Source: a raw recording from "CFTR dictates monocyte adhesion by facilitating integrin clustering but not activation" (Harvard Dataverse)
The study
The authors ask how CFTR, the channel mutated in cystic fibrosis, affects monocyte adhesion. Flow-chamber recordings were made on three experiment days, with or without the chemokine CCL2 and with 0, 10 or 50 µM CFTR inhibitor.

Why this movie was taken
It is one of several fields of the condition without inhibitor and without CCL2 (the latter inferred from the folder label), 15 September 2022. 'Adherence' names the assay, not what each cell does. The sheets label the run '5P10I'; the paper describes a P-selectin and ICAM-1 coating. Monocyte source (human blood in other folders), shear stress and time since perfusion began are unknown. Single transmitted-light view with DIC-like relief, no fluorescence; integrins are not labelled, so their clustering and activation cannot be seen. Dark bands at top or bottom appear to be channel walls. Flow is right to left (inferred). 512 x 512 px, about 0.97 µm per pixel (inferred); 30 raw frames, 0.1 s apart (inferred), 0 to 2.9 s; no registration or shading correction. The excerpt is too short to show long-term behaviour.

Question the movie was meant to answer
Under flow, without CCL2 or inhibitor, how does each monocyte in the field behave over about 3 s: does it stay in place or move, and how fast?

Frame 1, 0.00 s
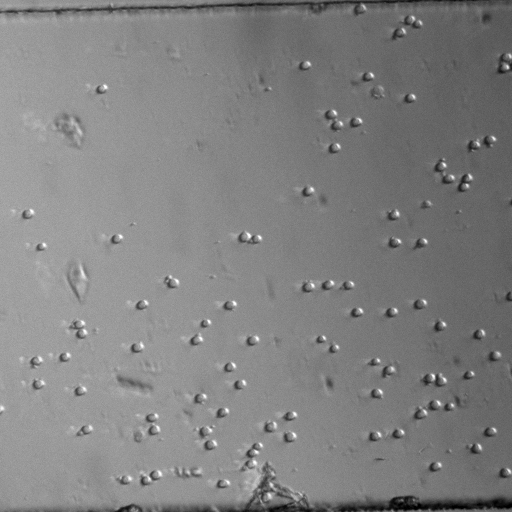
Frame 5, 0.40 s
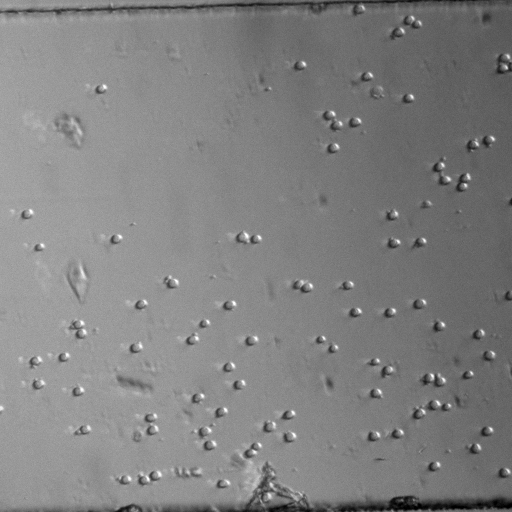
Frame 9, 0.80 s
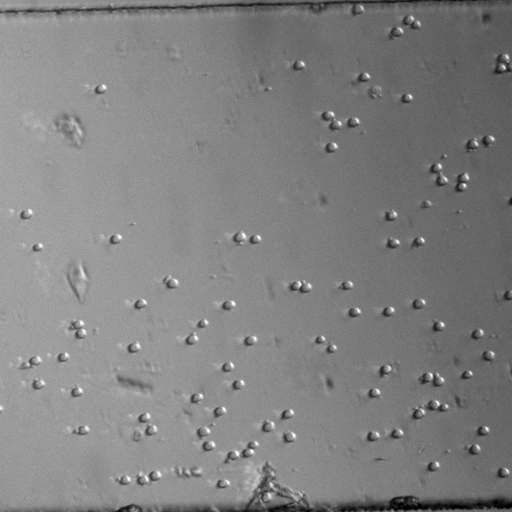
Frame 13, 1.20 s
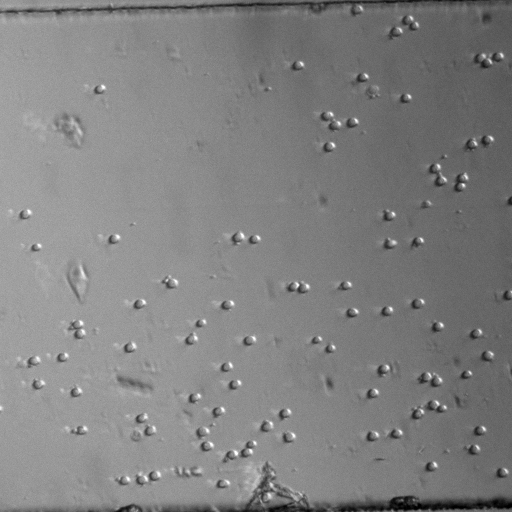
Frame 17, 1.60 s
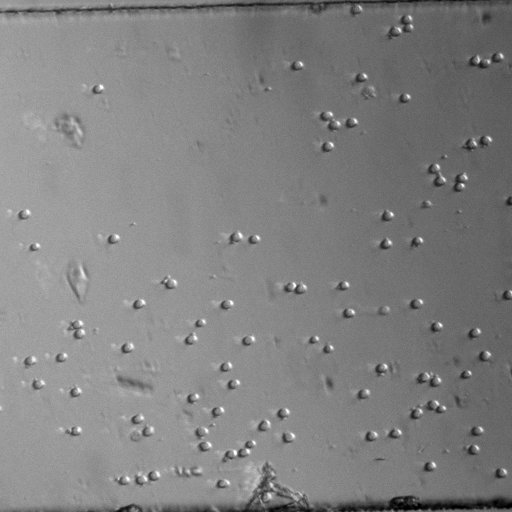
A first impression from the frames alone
Slipping monocytes leapfrog a bound neighbour on nearly the same flow line and land touching its downstream side. Seen: at 0.3-0.4 s the middle cell of the row blurs and a cell appears just downstream of the leader. At 1.6-1.7 s another travels about 40 µm and lies blurred just beyond its neighbour. In both cases the sideways offset between cells is only about 2-3 µm, less than a cell diameter, and the neighbour moves only about 1-2 µm. The notes treat these as skips, with the neighbour as a possible stop. A stop should leave the cell upstream, but these cells end downstream. Inference: the cell tumbles over or around the bound cell and is put down close to the wall in its lee, by flow or by passing bonds from cell to cell. The cell slipping past a pair near the wall debris and the two swinging past a third at the upstream edge end in a similar place. Known from other work: bound leukocytes can tether others through L-selectin and PSGL-1 and build strings along the flow. The alternative is a knock-on, where the slipping cell takes the neighbour's place and pushes it forward.

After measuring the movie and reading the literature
Slipping monocytes land just downstream of neighbours
In three monocyte slips seen from start to finish, the cell passed a slow or still neighbour within about 0.1 to 0.3 seconds and settled touching its downstream side; whether bonds between the cells or the flow alone placed it there is untested.

The tests that would settle the cause, namely selectin blockade, bead obstacles and fast or side-view imaging, cannot be run on these files. What follows is what is seen, then what is inferred.

Monocytes in this field creep at about 0.3 px per frame, and a few let go and slip. Both slips named by the first reader are real. In one, a cell fades over two to three frames, then moves about 24 px in 0.1 s and lies touching the far side of the leader, which steps less than 1 px. In the other, a cell moves 44 px in 0.1 s past a neighbour that moves 1.7 px. The bypassed cell keeps its row and, in the first event, its blebs, which does not fit a knock-on.

With CCL2, a third cell crosses 84 px, leaving a streak, and stops touching the downstream face of a cell that looks immobile. So 3 of 3 slips of 20 px or more that were followed to landing end this way. In two more movies a cell from out of view lands in the same position, making 5 of 5, though 2 of these prompted the idea. For the 3 independent cases, chance placement gives about 4e-4 over the field or 7e-3 on the same row. The class was set after the list was seen, so these are guides only.

Several measurements speak against a general rule. At least four slips of 5-8 px ended with no neighbour within 15 px. Slips of 10 and 13 px by cells already touching others ended beside neighbours. Slips within clusters could not be scored. One recaught cell left again after 1.7 s. Slips leaving the field were not counted. Swings round a touching neighbour to its downstream side are common, but flow alone would produce those.

Could the imaging make this? A single projected view cannot separate passing over from passing around, and a blurred landing may be motion, not height. At 0.1 s per frame the passage is not seen, so identity rests on position and blebs. Template positions shift when cells overlap, which may exaggerate the change in centre distance from 8.8 to about 11 px. The 3 s excerpt limits numbers. None of these would create the landing position itself.

Secondary capture is the best account, with flow steering alone the live rival. A review reports secondary tethering for human monocytes through L-selectin and PSGL-1 (PMC6527602). What may be left as new is recapture of cells that had already let go. The record does not mention it; the source paper could not be opened.

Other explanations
1. Flow alone: collision and the neighbour's wake steer and slow the cell so it rebinds the coating, without cell-cell bonds. For: deflection, return, lee position. Against, weakly: cells stop within one or two frames at contact distance, one while still blurred. Not excluded by any test here; about 33%.
2. Coincidence from crowding. Against: rates above; resident cells have an upstream neighbour in contact in only 6-11% of cases. For: only 3 independent cases and a class set afterwards; about 5%.
3. A membrane tether to the coating stops the cell by chance beside a neighbour. For: rolling neutrophils on P-selectin form tethers. Against: the 84 px (about 81 µm) move exceeds the 2-30 µm tethers in the abstract of PMC4928115, which are neutrophil values; about 4%.
4. Knock-on, the slipping cell replacing the neighbour. Against: row identity and blebs, neighbour steps of 0.8 and 1.7 px; about 3%.

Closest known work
Nearest opened: PMC6527602 (review, passages). It states that L-selectin/PSGL-1 in trans supports adhesion of human monocytes by secondary tethering on already adherent leukocytes, citing Lim et al. 1998 J Immunol (P-selectin, E-selectin and endothelium under flow) and Alon et al. 1996 J Cell Biol (PMC2121073). Neither primary paper was opened. Same: monocytes, P-selectin, flow, attachment helped by a neighbour. Left as possibly new: three captured cells had been on the surface already, let go, and were recaught, with the landing side resolved at 0.1 s. Whether the primary papers already show that is unchecked.
PMC4928115 (abstract only): rolling neutrophils microjump when a tether breaks. Same: sudden forward jump on P-selectin. Differs: no neighbour.
Hydrodynamic recruitment models are recalled from memory; the search did not return them.

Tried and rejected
First template detector gave ghost detections left of cells; replaced by an amplitude-based filter. Automatic new-track lists held many cluster and debris false positives, rejected by eye. One listed 14 px jump in CCL2 field 2, frames 22-23, is not visible as a jump. First crops used wrong coordinates. The follow script missed the neighbour in CCL2 field 2, so its immobility is judged by eye. Knock-on, splice and stage drift rejected.

